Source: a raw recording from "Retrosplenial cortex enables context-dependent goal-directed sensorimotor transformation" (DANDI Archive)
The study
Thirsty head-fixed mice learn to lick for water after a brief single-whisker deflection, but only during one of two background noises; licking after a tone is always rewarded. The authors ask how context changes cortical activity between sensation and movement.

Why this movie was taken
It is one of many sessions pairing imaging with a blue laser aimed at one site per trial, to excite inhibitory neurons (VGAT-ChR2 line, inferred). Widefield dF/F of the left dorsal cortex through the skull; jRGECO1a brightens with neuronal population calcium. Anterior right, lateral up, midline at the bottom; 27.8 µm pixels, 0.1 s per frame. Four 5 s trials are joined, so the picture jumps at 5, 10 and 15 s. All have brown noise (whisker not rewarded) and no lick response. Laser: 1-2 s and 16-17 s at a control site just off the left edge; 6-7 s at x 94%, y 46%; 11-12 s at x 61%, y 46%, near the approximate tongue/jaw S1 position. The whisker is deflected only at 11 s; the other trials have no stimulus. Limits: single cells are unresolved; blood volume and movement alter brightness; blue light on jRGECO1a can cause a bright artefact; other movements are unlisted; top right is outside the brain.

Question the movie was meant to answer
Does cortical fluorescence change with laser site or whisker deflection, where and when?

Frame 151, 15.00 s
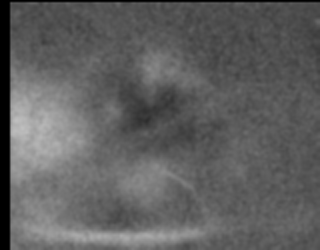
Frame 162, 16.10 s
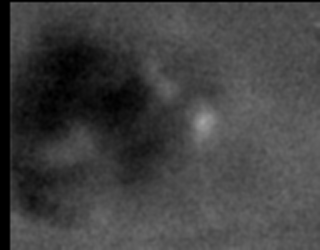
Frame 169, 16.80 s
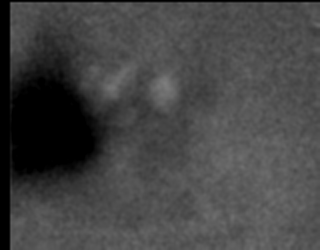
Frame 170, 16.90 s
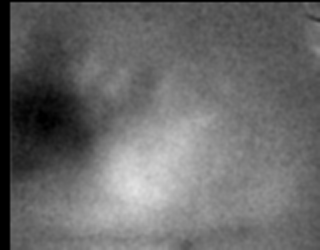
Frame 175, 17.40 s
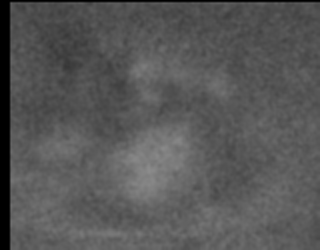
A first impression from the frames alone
The 'control' laser starts a reproducible fall, partial refill and second fall, with a spared posteromedial island. In both control trials posterior cortex drops by about 0.1 s after light onset, eases at about 0.2 s (1.2, 16.2 s) and drops again at 0.3 s (1.3, 16.3 s). The first trough (1.1, 16.1 s) has two dark lobes around the same spared posteromedial island, although cortex entered the two trials in different states. The background treats this site as a control. The repeated timing suggests a laser-locked, damped rhythm near 5 Hz. It could be a visual response to the flash, in which the island is the activated area and the lobes are suppressed surround, or a network rhythm started by interneurons driven by scattered light. If it holds up, this site is not a neutral baseline.

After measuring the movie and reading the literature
"Off-brain" control laser dims the mouse's posterior cortex
When a laser was pointed just outside the brain as a harmless control, fluorescence reporting nerve-cell activity at the back of the cortex dropped within 0.2 s and partly bounced back in all six stimulus-free trials examined in three mice, so this control may not be a neutral baseline.

The decisive tests are missing: no control beam in opsin-negative jRGECO1a mice, and no laser-off trials from the same sessions. What is seen is therefore firmer than its cause.

Seen: in 6 of 6 no-stimulus control trials, from three mice, posterior cortex darkened by 2.1 to 3.0% dF/F by the second 0.1 s frame and recovered by 0.7 to 1.7% in the next. The four trials outside this movie show it on their own. With whisker trials included, the fall is in 8 of 10; the two exceptions are PB189 trials with licking, where a large response may mask it. The refill may be ordinary, because spontaneous drops of this size also rebound (p=0.19).

The spared patch is also real: 6 of 6 no-stimulus and 9 of 10 control trials. Similar spontaneous drops do not spare it. It then falls as well within 0.4 s.

The second fall does not hold up as a fixed feature. It occurs in 5 of 6 trials, unevenly, and reaches only p=0.11 outside this movie. Later swings are unusually large in 3 of 6 trials but share no phase. Five hertz is the sampling limit. The proposed rhythm is unproven.

Inferred: I favour local photoinhibition by light reaching posterior cortex (about 70%). With a frontal beam at the same timing, posterior cortex rose slightly in 2 of 2 trials, which argues against a flash, sound or arousal as the sole cause, though in one mouse. A tdTomato mouse showed no such fall in 3 of 3 control trials; that argues against a blood or general optical effect but cannot isolate the opsin. Against my reading, the fall extends 3 to 5 mm in 2 of 6 trials, farther than light alone should reach, and a smooth halo does not explain the patch. A similar onset form is clear in only 2 of 6 trials at other sites. Whether the flash excites the patch is untested; a faint spot under the frontal beam is only suggestive.

Averaging, baseline subtraction and trial joins cannot create the fall; clipping makes it look smaller.

The paper calls these trials non-stimulated, beam outside the brain, and uses them as baseline. I found no report of this effect, but could not see Fig. 4C. The nearest paper I opened, Li et al. 2019 (PMC6892606), already shows spread beyond a millimetre. What is left as new is the case: an active 'off-brain' control in these sessions. Whether it altered behaviour or the paper's conclusions was not tested.

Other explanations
1. Flash-evoked activation of the island on top of silencing (about 25%; compatible with the best explanation). For: a small bright spot near the same place with the frontal laser in 2 of 2 PB187 trials. Against: only the top 9% and 3% of laser-free times, absent at 61,46, off-centre in other mice. Not shown.

2. Whole fall as a visual, sound or arousal response to the laser (about 12%). Against: no posterior fall in 2 of 2 frontal-laser trials. For: only one mouse; a beam behind the head may look different to the animal from a frontal one, and no masking or eye-shield test exists.

3. Laser-locked damped rhythm near 5 Hz (about 8%). For: swings are unusually large in 3 of 6 trials, second fall 5 of 6. Against: held-out p=0.11, no common phase, Nyquist sampling.

4. Light or sensor artefact (about 5%). Blue light brightens jRGECO1a; pulses and frames are interleaved; tdTomato shows no fall. Against excluding it: tdTomato is a different fluorophore.

5. Blood or movement (<5%): the fall is too fast for blood, and 0 of 3 tdTomato control trials show this pattern, though that movie has movement flicker.

6. Chance: negligible for the fall; open for the second fall.

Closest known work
Nearest: PMC6892606 (Li et al. 2019; opened, passages read). Same: blue-light photoinhibition in VGAT-ChR2 mice spreads 1 mm or more, beyond the light, with rebound after offset. Differs: light on cortex, spike recordings. Left as new: a fall under a control beam aimed outside the brain in this dataset, and the briefly spared patch.

PMC4686123 (opened, passages): stray optogenetic light can activate the retina. Differs: red light deep in brain; no cortical silencing.

PMC8457825 (opened, passages): uneven effects around an inactivated site in monkey V1. Differs: species, opsin, needs a visual stimulus.

PMC7012611 (opened, passages): network models of interneuron photostimulation; about 10% of one set of networks oscillated. Differs: no off-target control.

PMC12894671 (opened, passages): spontaneous and visually evoked 5 Hz oscillations in visual and retrosplenial cortex. Differs: voltage imaging, visual stimulus; my data cannot establish 5 Hz.

PMC13707375 (opened, passages): scanning tool citing about 1 mm spread and offering controls with mirrors moving and laser off. Differs: methods, no such finding.

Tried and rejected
Fixed 5 Hz rhythm: not supported (held-out second fall p=0.11, no common phase), although late swings are unusually large in 3 of 6 trials. Whole effect as a flash response: disfavoured by 2 frontal-laser trials in one mouse. Refill as a special feature: not separable from rebounds after spontaneous drops (p=0.19). Island as a by-product of any large drop: rejected (mean -0.19 over 20 spontaneous drops against +1.75). Island as a visual response: only suggestive. 'Same onset form around all laser sites': rejected on recheck (clear in 2 of 6 trials). 'Low until light off in every trial': rejected (first trial recovers early).

Processing check. Subtracting a fixed value per pixel cannot create a time course. Five-frame averaging limits timing to 0.1 s and forbids reading a frequency, but cannot create the fall. All comparisons lie within one trial, so the joins cannot either. Clipping at black hides depth: it affected 0-63% of strip pixels at +0.1, so falls and rises are underestimated, and it could distort the second fall. The tdTomato control trials had 1.6, 2.9 and 2.6% of room above the floor, enough to show a fall even in the tightest. Only a few trials per session were excerpted.

